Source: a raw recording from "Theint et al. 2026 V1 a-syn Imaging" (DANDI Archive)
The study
The authors inject primary visual cortex (V1) of Thy1-jRGECO1a mice with alpha-synuclein pre-formed fibrils, which seed aggregates, or a control solution. They image the awake mice through a cranial window over the following months to ask how cortical alpha-synuclein pathology affects spontaneous and visually evoked neuronal activity.

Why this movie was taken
It is one recording of many, across mice, depths and months. Mouse 123, awake and head-fixed, faces a black screen 8 months after injection; no gratings are shown. Whether it received fibrils or control is not stated. The plane is in upper-layer V1, 200 µm deep. Left: jRGECO1a fluorescence, a red calcium indicator that brightens when neurons and their processes fire; it does not report aggregates. Right: rise above each pixel's 30th percentile in the clip, 0% (black) to +63% (white), same field; faint flickering grain is photon noise. 1.1 µm per pixel; 150 frames, 0.4 s apart, 0 to 59.6 s. It is an excerpt (raw frames 878-1477 of 3000, 10 per s, 4 averaged), rigidly aligned and smoothed; motion in depth remains, bleaching is uncorrected, and brief events are blurred. The picture may be rotated or mirrored.

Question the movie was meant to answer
Which structures, if any, change in brightness without visual stimulation, when, how often and how strongly, and do they change together or separately?

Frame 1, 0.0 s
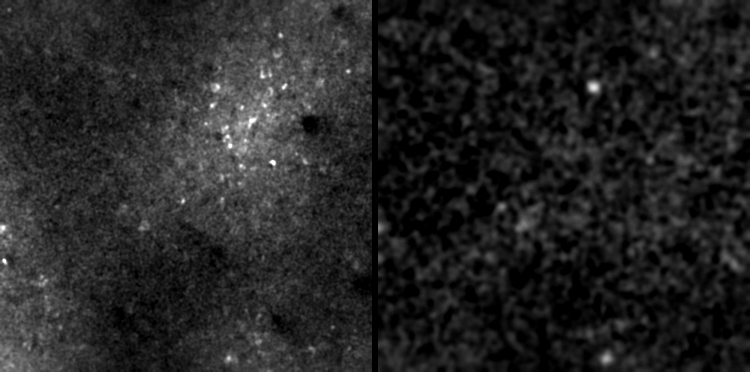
This is a patch of upper-layer visual cortex in an awake mouse, where excitatory pyramidal neurons sit in a dense felt of dendrites and axons fed by penetrating vessels. When a neuron fires, voltage-gated channels admit calcium, which binds jRGECO1a and brightens it. The signal then falls as calcium is pumped out, and in Thy1-jRGECO1a mice this is fast: after a visual response in V1, half of it is gone within about 0.11 to 0.18 s (PMC6181368). A rise lasting several 0.4 s samples therefore suggests continued firing. With a black screen, any activity must come from recurrent cortical circuits, thalamic and long-range inputs, and arousal or movement. The study asks whether alpha-synuclein aggregates alter such firing, but this animal's treatment is unstated and aggregates are invisible here.

At the start most of the tissue is near its baseline, with only a few structures active. One compact structure in the brighter neuropil is strongly elevated, another near the field's edge moderately so, and a soma-sized patch between them faintly. Each coincides with a visible structure in the fluorescence image, so these are probably neurons or thick processes caught during or just after firing. Many other bright puncta show no rise; they may be quiet processes, or indicator trapped in lysosomes, as known for jRGECO1a (PMC4846379). The dark round gaps are probably vessels. Sparse, separate activity fits quiet cortex, but one frame cannot show timing.

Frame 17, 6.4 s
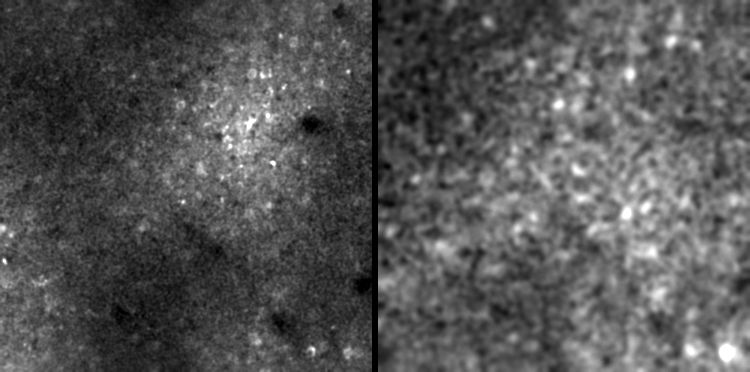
The network here alternates between quiet and shared activity rather than firing steadily. At 1.2 s the neuropil rose by about 17% across the field, and several compact, probably neuronal structures were bright with it, including the strongest from the first frame. By 2.0 s nearly all of this had fallen below baseline. A second field-wide rise of similar size followed at 3.6 to 4.0 s, with one compact structure in the central cluster standing out, and faded stepwise by 4.8 s. After small swings, a larger rise, about 27%, appeared at 6.4 s, with ring-like, soma-sized profiles newly visible. Its strongest spots mostly differ from those at 1.2 s, so the active cells were probably not one fixed group.

The diffuse part is probably calcium in many unresolved axons and dendrites, driven by recurrent, long-range or arousal-related input. Running alone is a weaker explanation, since in darkness it hardly activates excitatory V1 neurons in other recordings (PMC5030095). Vessels hold no indicator, so their shadows should stand out more simply because the surrounding tissue brightens. Most sharp puncta keep their contrast at 6.4 s, which argues against a large shift in depth, although a few change and a small one is possible. The discrete rises remain the safer evidence of firing.

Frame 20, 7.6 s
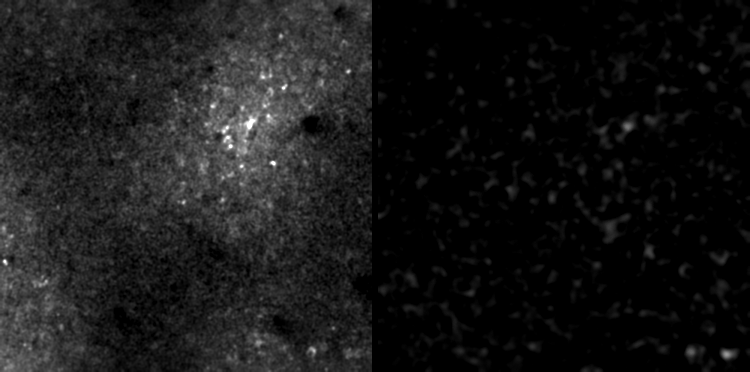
The shared episode is ending, and the diffuse signal and individual structures switch off on different schedules. The neuropil stays raised at 6.8 s, weakens by 7.2 s, and by 7.6 s is at or below baseline almost everywhere. Most compact rises at 6.4 s have already faded by 6.8 s, while a few others brighten for only one frame or so, which fits brief, staggered firing by different cells or processes.

A neighbouring pair of probably neuronal structures near the field's edge behaves differently: both stay strongly elevated through 7.2 s and remain above baseline at 7.6 s. The larger one is among the strongest signals seen so far, peaks at 6.8 s and is still about half as strong at 7.6 s. Because this indicator clears within a fraction of a second in Thy1 mice, the pair probably kept firing after most inputs had stopped, though a heavy calcium load could also slow its return.

The neuropil's fall over about 0.8 s is compatible with that fast clearance once input stops, so its steepness is not itself a sign of motion. Some change in focus as the ring-like somata fade cannot be excluded.

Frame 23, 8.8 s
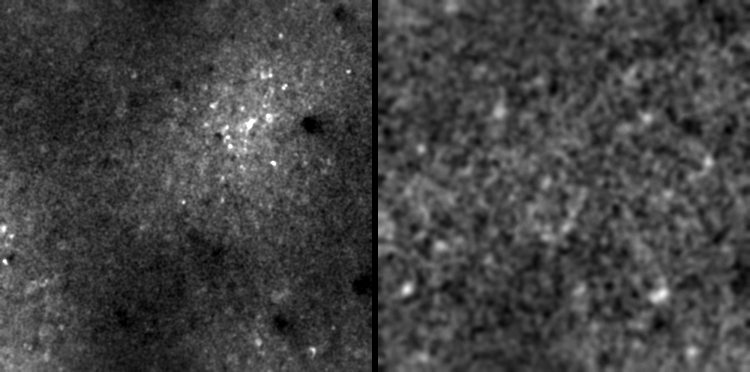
The cortex is entering another shared rise about two seconds after the last one, and this one builds up rather than switching on in one step. The edge pair has fallen to baseline by 8.0 s, so it did not carry its activity into the new episode. The neuropil then rises faintly at 8.0 s, more at 8.4 s and clearly across the whole field by 8.8 s, by about 19%. A few compact structures stand out only at the end, the strongest being a soma-sized patch near a vessel that also appears in the fluorescence image, so it is probably a neuron.

Repeated arousal or recurrent drive could produce such a build-up, with inputs filling with calcium before individual cells stand out. The sharp puncta keep their average contrast while the neuropil rises, so a large change of depth or a change in illumination is unlikely to be its source. A few puncta do dim and others appear, so small movements probably accompany the rise and may contribute to single spots.

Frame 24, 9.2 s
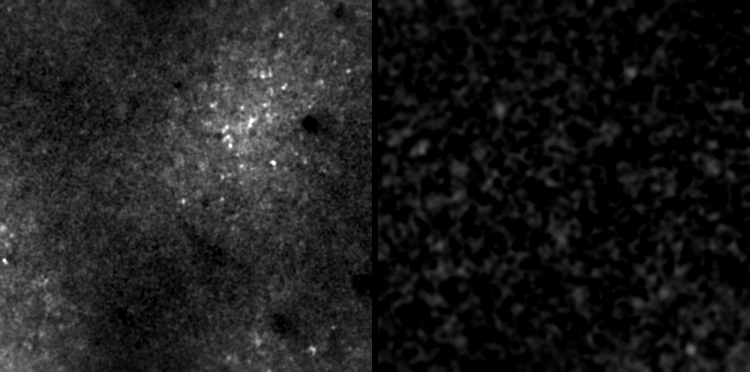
The shared episode is over: within one 0.4 s step the neuropil drops from a clear field-wide rise to near or below baseline almost everywhere. The soma-sized patch near the vessel, the strongest at 8.8 s, shrinks to a faint trace. A few compact structures stay weakly elevated, including one away from the bright neuropil and a punctum near the edge. These may be processes still clearing calcium, though their residual signals are barely above the noise.

Such an abrupt fall fits synchronous input that simply stops, because in Thy1-jRGECO1a cortex about 0.4 s is two to three half-decay times. It does not require movement, although movement could sharpen it. The sharp puncta, having varied slightly at the peak, are back at their usual contrast, so any shift in depth was small and brief. The patch's rise therefore looks like a short event of its own within the episode, but with a single bright frame a passing change of focus cannot be ruled out.

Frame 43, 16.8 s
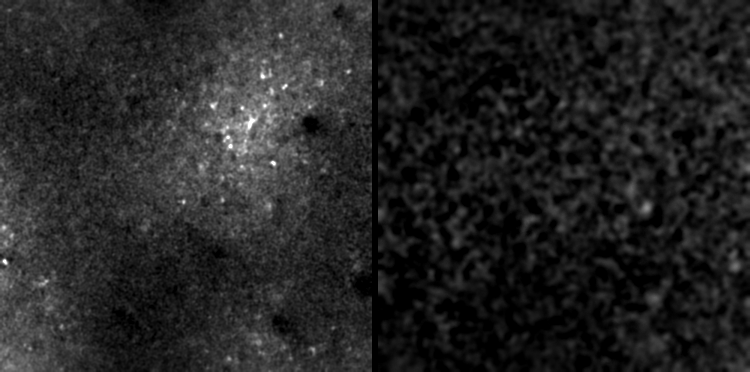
The tissue comes to rest after a run of shared rises rather than a single one. The neuropil shows only a weak, patchy elevation at 10.4 s, is raised across the field by about 13% at 12.4 s, falls well below baseline from 12.8 to 13.6 s, and rises again at 14.0 to 14.4 s, by about 18%. After another trough at 15.2 s it rises more weakly at 16.0 s. Episodes one and a half to two seconds apart fit bouts of recurrent or arousal-related input, each ending before the next begins.

Three compact structures stand out at 14.4 s: one within the bright central cluster of puncta, one in the dimmer neuropil, and one beside the vessel at the field's edge. They probably belong to neurons or thick processes recruited during that bout. They were not equally bright at 12.4 or 16.0 s, so successive episodes recruit different members. Most sharp puncta hold their contrast at the peak, so depth movement is unlikely to explain the whole rise.

At 16.8 s a soma-sized patch below the bright neuropil is weakly raised, and the structure beside the edge vessel faintly so, while the neuropil is near baseline. Such local rises are more likely to be separate firing, but they are small.

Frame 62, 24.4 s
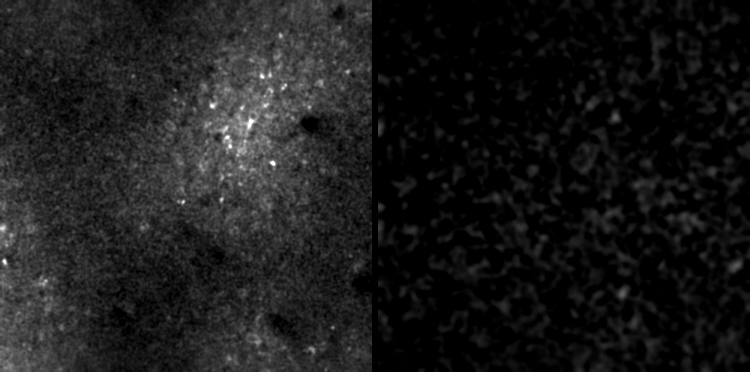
The cortex goes through two strong shared episodes in quick succession, each with its own leading structures. After a weak rise at 17.2 s, the neuropil is raised by about 18% at 18.4 to 18.8 s. A group of neighbouring structures in the side neuropil patch brightens with it, peaks at 18.8 s and still glows at 19.2 s, when the neuropil is already near baseline. A structure near the field's edge also persists. They probably fired through the end of the episode and are now falling silent.

From 20.0 s a compact, ring-like, soma-sized structure on the lower fringe of the bright neuropil brightens ahead of the next diffuse rise. It is the strongest signal at 20.4 s, up by about two thirds, and still strong at 20.8 s. It is the faint soma-sized patch of the first frame, so this is probably the same neuron firing a burst. Its signal then falls in steps and is indistinct by 22.0 s, while the neuropil declines slowly from 20.4 to 22.0 s, unlike the abrupt endings before it.

By 23.2 s nearly everything is below baseline, and at 24.4 s only weak spots remain. The uneven background at 18.0 s, raised on one side, could be regional input or tissue tilting in depth.

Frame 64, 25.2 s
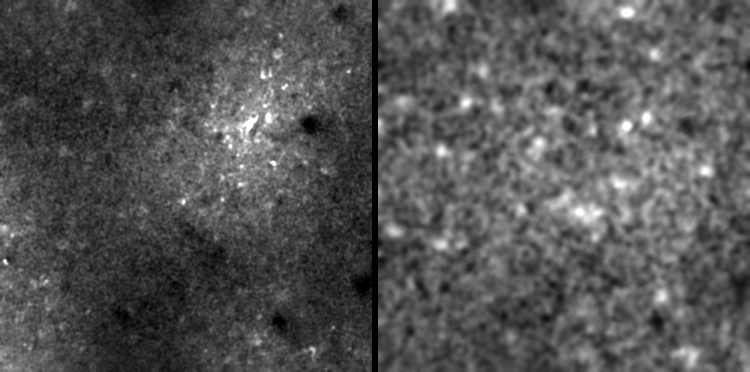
The cortex is entering another shared rise, about two seconds after the last one faded, and it builds over at least two steps. The neuropil is near baseline at 24.4 s, modestly raised at 24.8 s and strongly raised across the field by 25.2 s, by about 27%, matching the largest episode so far. One compact structure in the central cluster leads: it stands out at 24.8 s and is still bright at 25.2 s, when a close neighbour joins it. This persistence fits a thick process or small part of a neuron gaining calcium early in the episode. Most other spots at 24.8 s give way to different ones, including a broad patch at the lower fringe of the bright neuropil, as if successive inputs reach different cells.

A ring-like profile also appears above the cluster, and vessel shadows stand out as the surrounding neuropil brightens. A few puncta dim, so a small movement may accompany the second step. Most keep their full contrast, however, so a large change of depth is unlikely and the rise probably reflects calcium in many axons and dendrites. Single spots that appear only at 25.2 s remain the least secure evidence of firing.

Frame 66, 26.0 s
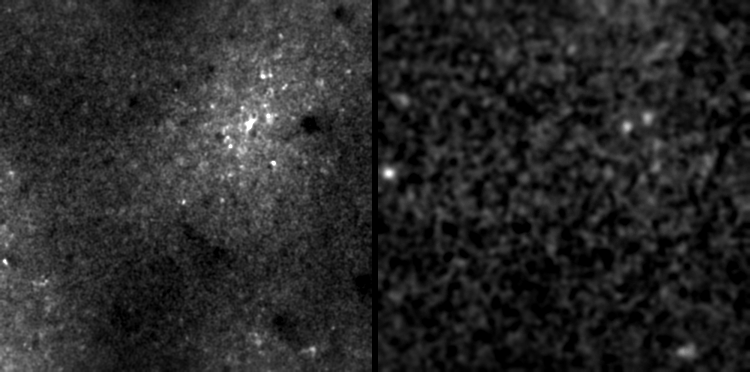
The shared episode is ending, but the pair in the central cluster outlasts it. The neuropil is still raised at 25.6 s, less than before, and falls to near baseline by 26.0 s. The pair stays strong through 25.6 s and is only partly dimmed at 26.0 s, with both members declining together. Because jRGECO1a clears in a fraction of a second in these mice, this longer signal suggests that firing continued and tapered off after the wider input stopped, perhaps in two processes of one neuron or in two co-driven cells. A structure near the far lower edge persists similarly.

The broad patch on the neuropil's lower fringe has largely gone by 25.6 s, and a third punctum near the pair is distinct only in that frame. These were probably brief events, or passed through focus.

The diffuse signal falls over about 0.8 s, as fast clearance would allow, and most sharp puncta keep their contrast throughout. The pair's persistence after the field has returned to baseline is therefore good evidence that it was active, not merely carried into view. A punctum in the side neuropil newly brightens at 26.0 s, probably from separate firing.

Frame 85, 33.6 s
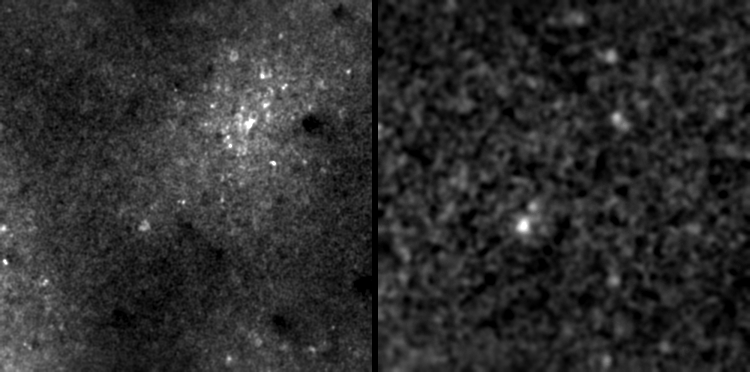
The cortex passes through several weaker shared rises before one neuron takes over. The central pair has faded by 27.2 s, as expected once calcium is pumped out. A field-wide rise of about 16% follows at 27.6 s, with two compact structures at the field's edges strongly bright, and declines stepwise by 28.8 s. Smaller rises come at 29.2, 30.4 and 31.6 s, each separated by a return to or toward baseline. Such repeated, modest episodes fit fluctuating recurrent or arousal-related input.

At 32.4 s the neuropil dips well below baseline. At 32.8 s, while it is still low, the soma-sized neuron on the lower fringe of the bright neuropil switches on, in the same place as at 20.4 s. It stays raised at 33.2 s and is the strongest signal at 33.6 s, with a smaller neighbour that may be its process. Its start against quiet neuropil suggests a burst of its own that the mild diffuse rise at 33.6 s then joins.

A structure in the central cluster also brightens at 33.6 s, close to the earlier pair but not matching it, so nearby processes appear to be recruited separately. The ring-like profile above the cluster returns too, from firing or a slight change of focus.

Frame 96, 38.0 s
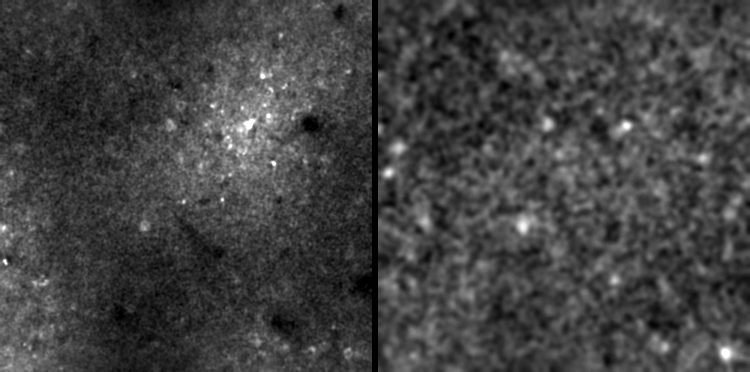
The tissue goes through two more shared swings and enters a third. The neuropil is raised at 34.4 s, near baseline at 35.2 s, strongly raised at 35.6 to 36.0 s, low by 36.4 s, lower still at 37.2 s, and raised again at 37.6 to 38.0 s. Waves of recurrent or arousal-related input about two seconds apart could drive this, and falls within 0.4 s are compatible with the fast clearance of jRGECO1a in Thy1 mice. The sharp puncta keep their contrast through these swings, so defocus is unlikely to be the main cause.

The lower-fringe neuron follows its own course. It is strong at 33.6 and 34.0 s, weaker at 34.4 and 34.8 s, still distinct at 35.2 s when the neuropil is low, lost at 35.6 to 36.0 s while the neuropil is high, and back from 37.6 s. Repeated bursts explain this best. A very bright structure beyond the vessel at 36.0 s vanishes within 0.4 s, as a short burst would.

A central-cluster structure and one near the far lower corner brighten together at both 34.4 and 38.0 s. The corner structure is the larger member of the edge pair active at 6.4 to 7.6 s, so it too is a repeated participant. The two may be co-recruited, or share a returning focal depth.

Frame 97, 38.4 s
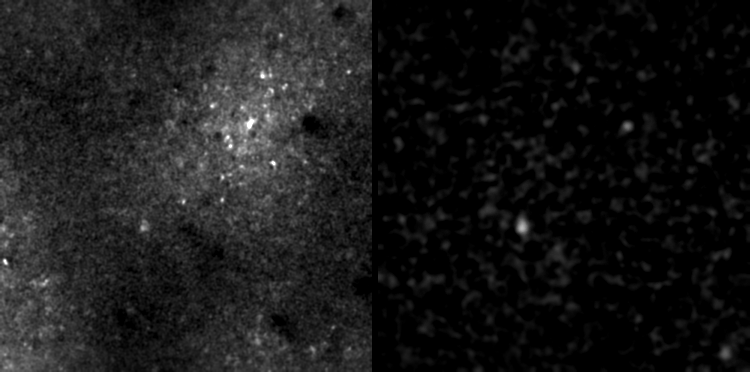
The third shared swing is over within one 0.4 s step, but three structures outlast it. The neuropil falls to or below baseline almost everywhere, while the lower-fringe neuron stays clearly elevated, the central-cluster structure dims but remains distinct, and the one near the far lower corner falls to about half. The neuron stands out even more from its surroundings than at 38.0 s, so it probably went on firing after the shared input stopped. The corner structure's halving is closer to what calcium extrusion alone would give.

The ring-like profile above the cluster and a punctum in the side neuropil disappear with the diffuse signal. None of the sharp puncta loses contrast, however, so the tissue has not clearly moved in depth, and the neuron's persistence is best read as activity. The joint persistence of the other two modestly favours co-recruitment, because a shared return to focus would have to occur without disturbing their neighbours.

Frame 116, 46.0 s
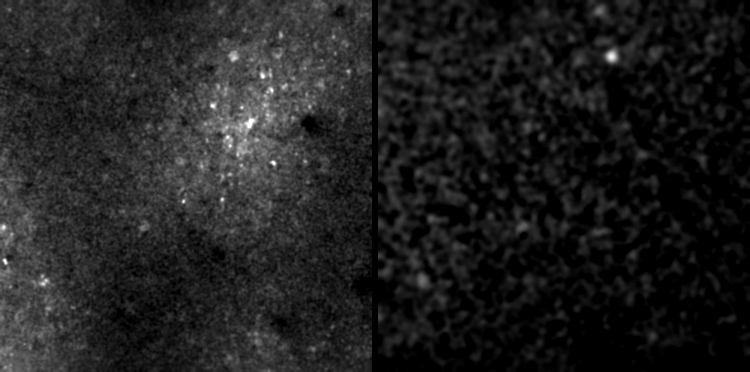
Individual neurons and processes now dominate, while the neuropil stays near or below baseline from 38.4 to 46.0 s, the longest lull in shared activity so far. A distinct group becomes active between 40.4 and 43.2 s. The compact structure in the bright neuropil that led the first frame is raised for about two seconds. The one near the far lower edge climbs from 41.6 s to a peak at 42.4 s and fades by 43.2 s, and two smaller ones join at 41.6 to 43.2 s. These are the same sites that were bright at 0.0 to 1.2 s. Reactivation of an ensemble would explain this, and such coactive groups are known in awake mouse V1 (PMC8376248). The fine texture between them also resembles the opening more than at other times, so a shared focal depth may help reveal them.

The lower-fringe neuron has faded by 39.6 s, is weakly raised from 40.4 s, peaks at 43.6 to 44.0 s with its surroundings low, and declines to a modest trace at 46.0 s. Several seconds of raised signal suggest sustained or repeated firing.

A structure in the side neuropil is bright at 44.8 to 45.2 s, and the soma-sized profile above the central cluster at 45.6 to 46.4 s, peaking at 46.0 s. Local inputs appear to activate cells in turn without a field-wide rise.

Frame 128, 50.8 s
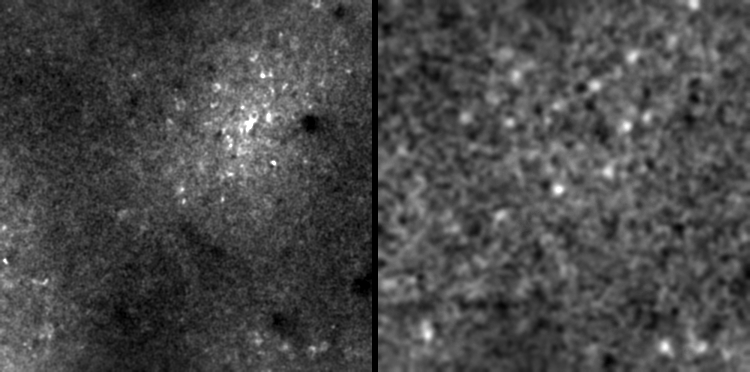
The cortex moves from isolated local activity into another strong shared episode. The soma-sized profile above the central cluster, prominent at 46.0 s, is gone by 46.8 s, when the neuropil lies well below baseline. Against that low background, one structure at the outer edge of the side neuropil starts to brighten. It is very strong at 47.2 and 47.6 s, falls to a trace by 48.4 s and returns more weakly at 49.2 s. It coincides with a punctum already visible beforehand, so it is probably a process that fired a burst, then perhaps a smaller one. The rest of the field shows only weak, patchy rises meanwhile.

After a dip at 49.6 s the neuropil climbs steadily through 50.0 and 50.4 s to a strong field-wide rise of about 22% at 50.8 s. A central-cluster structure leads at 50.0 s and stays bright in the same place, while many other compact spots appear only at the end. Recurrent or arousal-related input could recruit them together. A few sharp puncta dim and average contrast is slightly lower at 50.8 s, so here a small change of focus probably does contribute, and that late crowd is weaker evidence of firing.

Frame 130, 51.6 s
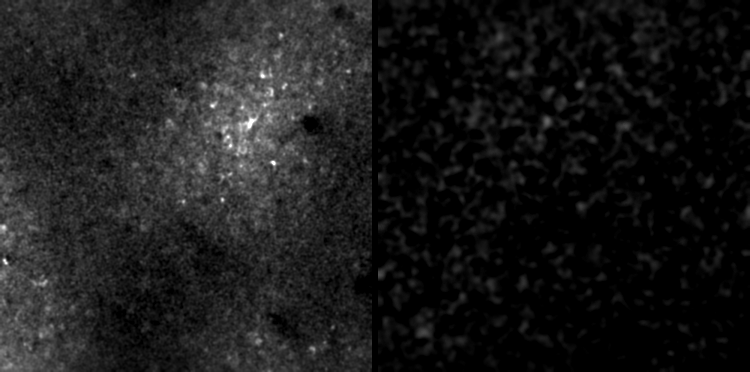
The shared episode collapses, and one probable neuron peaks as it ends. The neuropil is much lower by 51.2 s and at or below baseline by 51.6 s. During that fall, a ring-shaped soma on the fringe of the bright neuropil, with only a faint profile at 50.8 s, becomes by far the strongest signal, about 80% above its usual level. The ring fits cytosolic jRGECO1a around a nucleus. Brightening against the falling diffuse signal suggests a burst of its own, perhaps driven by late local input.

By 51.6 s it has dropped to about a third of that peak. In Thy1-jRGECO1a cortex, where half the signal clears in under 0.2 s, this is what a short burst should leave, so the soma need not have left the plane. This makes it one of the clearer single-cell events, although some change of focus as the late crowd disappears cannot be excluded.

A punctum farther out also brightens as the neuropil falls, peaks at 51.2 s and fades by 51.6 s, so late activity is not confined to one cell. Most of the crowd from 50.8 s is already gone by 51.2 s, which fits very brief firing or a passing shift.

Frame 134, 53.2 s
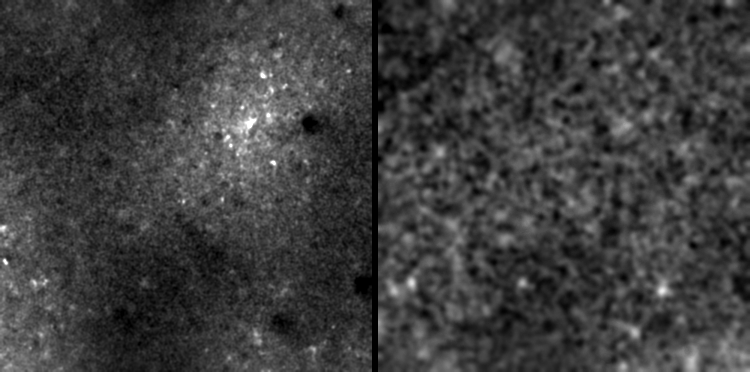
The cortex drops to its quietest state of this stretch and then rebounds into another shared rise, about two seconds after the last peak. The neuropil is far below baseline at 52.0 s and only slightly recovered at 52.4 s. It is raised across the field within one step by 52.8 s, and rises a little further to about 17% at 53.2 s. Renewed arousal-related or recurrent input could fill many axons and dendrites with calcium this quickly, since jRGECO1a rises faster than it decays.

Different structures accompany successive steps. Two compact ones above the central cluster are clearest at 52.8 s and weaker by 53.2 s. Three in the lower field are then clearest. One grows from a faint patch at 52.8 s, as expected of a neuron still gaining calcium, and another appears almost entirely at 53.2 s. Such a hand-over fits inputs reaching different cells in turn.

Vessel shadows stand out at 53.2 s as the tissue around them brightens. Only a couple of sharp puncta dim, so movement is not clearly the source of the rise, though the brief pair is seen too shortly to separate firing from a slight change of focus.

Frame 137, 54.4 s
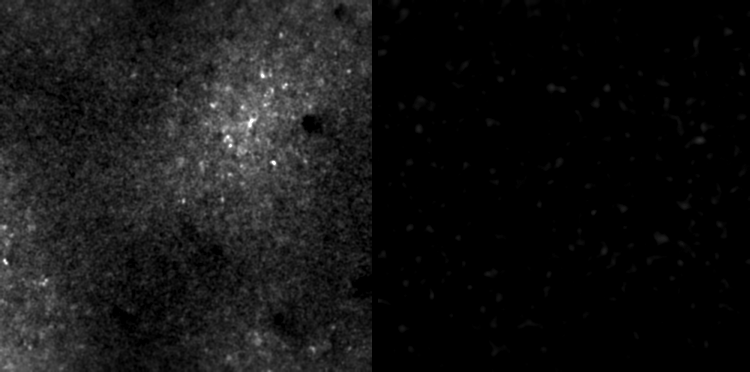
The shared episode is winding down, leaving the cortex quiet with no clearly active neuron by 54.4 s. The neuropil drops sharply by 53.6 s, holds a weak, patchy elevation through 54.0 s, then falls to or below baseline almost everywhere. With an indicator that clears in a fraction of a second, residual calcium cannot easily hold the signal level from 53.6 to 54.0 s, so weak continuing input is the likelier explanation.

The strongest lower-field structures from 53.2 s are only faint traces by 53.6 s, so they give little evidence of a sustained burst. A structure beside the central cluster is most distinct at 53.6 s, after the field has fallen, and is lost by 54.0 s, which fits brief local firing followed by clearance.

The weak residual signal favours the lower field at 53.6 s and the upper field at 54.0 s. This could be a shift in which inputs are active, or tissue tilting slightly in depth; the movie cannot decide between them.

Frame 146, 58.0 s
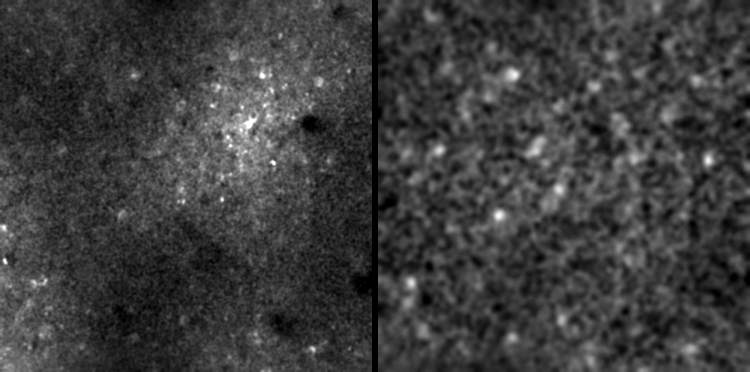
Single neurons lead a short, uneven episode, and a second, stronger one then spreads through the neuropil. At 54.8 s, with the diffuse signal only weakly raised, the structure beside the central cluster that was bright at 53.6 s brightens strongly for one frame, and others near the far lower edge and beside the edge vessel join it. The lower-fringe neuron switches on with them, peaks at 55.2 s at about 40% and is gone by 56.0 s, another short burst from a cell that has fired repeatedly. The neuropil rises more at 56.0 s, mainly in the lower field, then is below baseline almost everywhere by 56.8 s. The lopsided rise could be regional input, but tilt in depth would look similar.

From 57.2 s a punctum outside the bright neuropil and a structure on its lower fringe brighten, and by 57.6 s they are the strongest signals while the neuropil is only modestly raised. Both weaken by 58.0 s as the neuropil climbs to about 17%, so they probably fired their own bursts early in the episode. Other compact spots appear only at 58.0 s. Several sharp puncta dim at 56.0 and 57.6 s, so small movements may contribute to these spots.

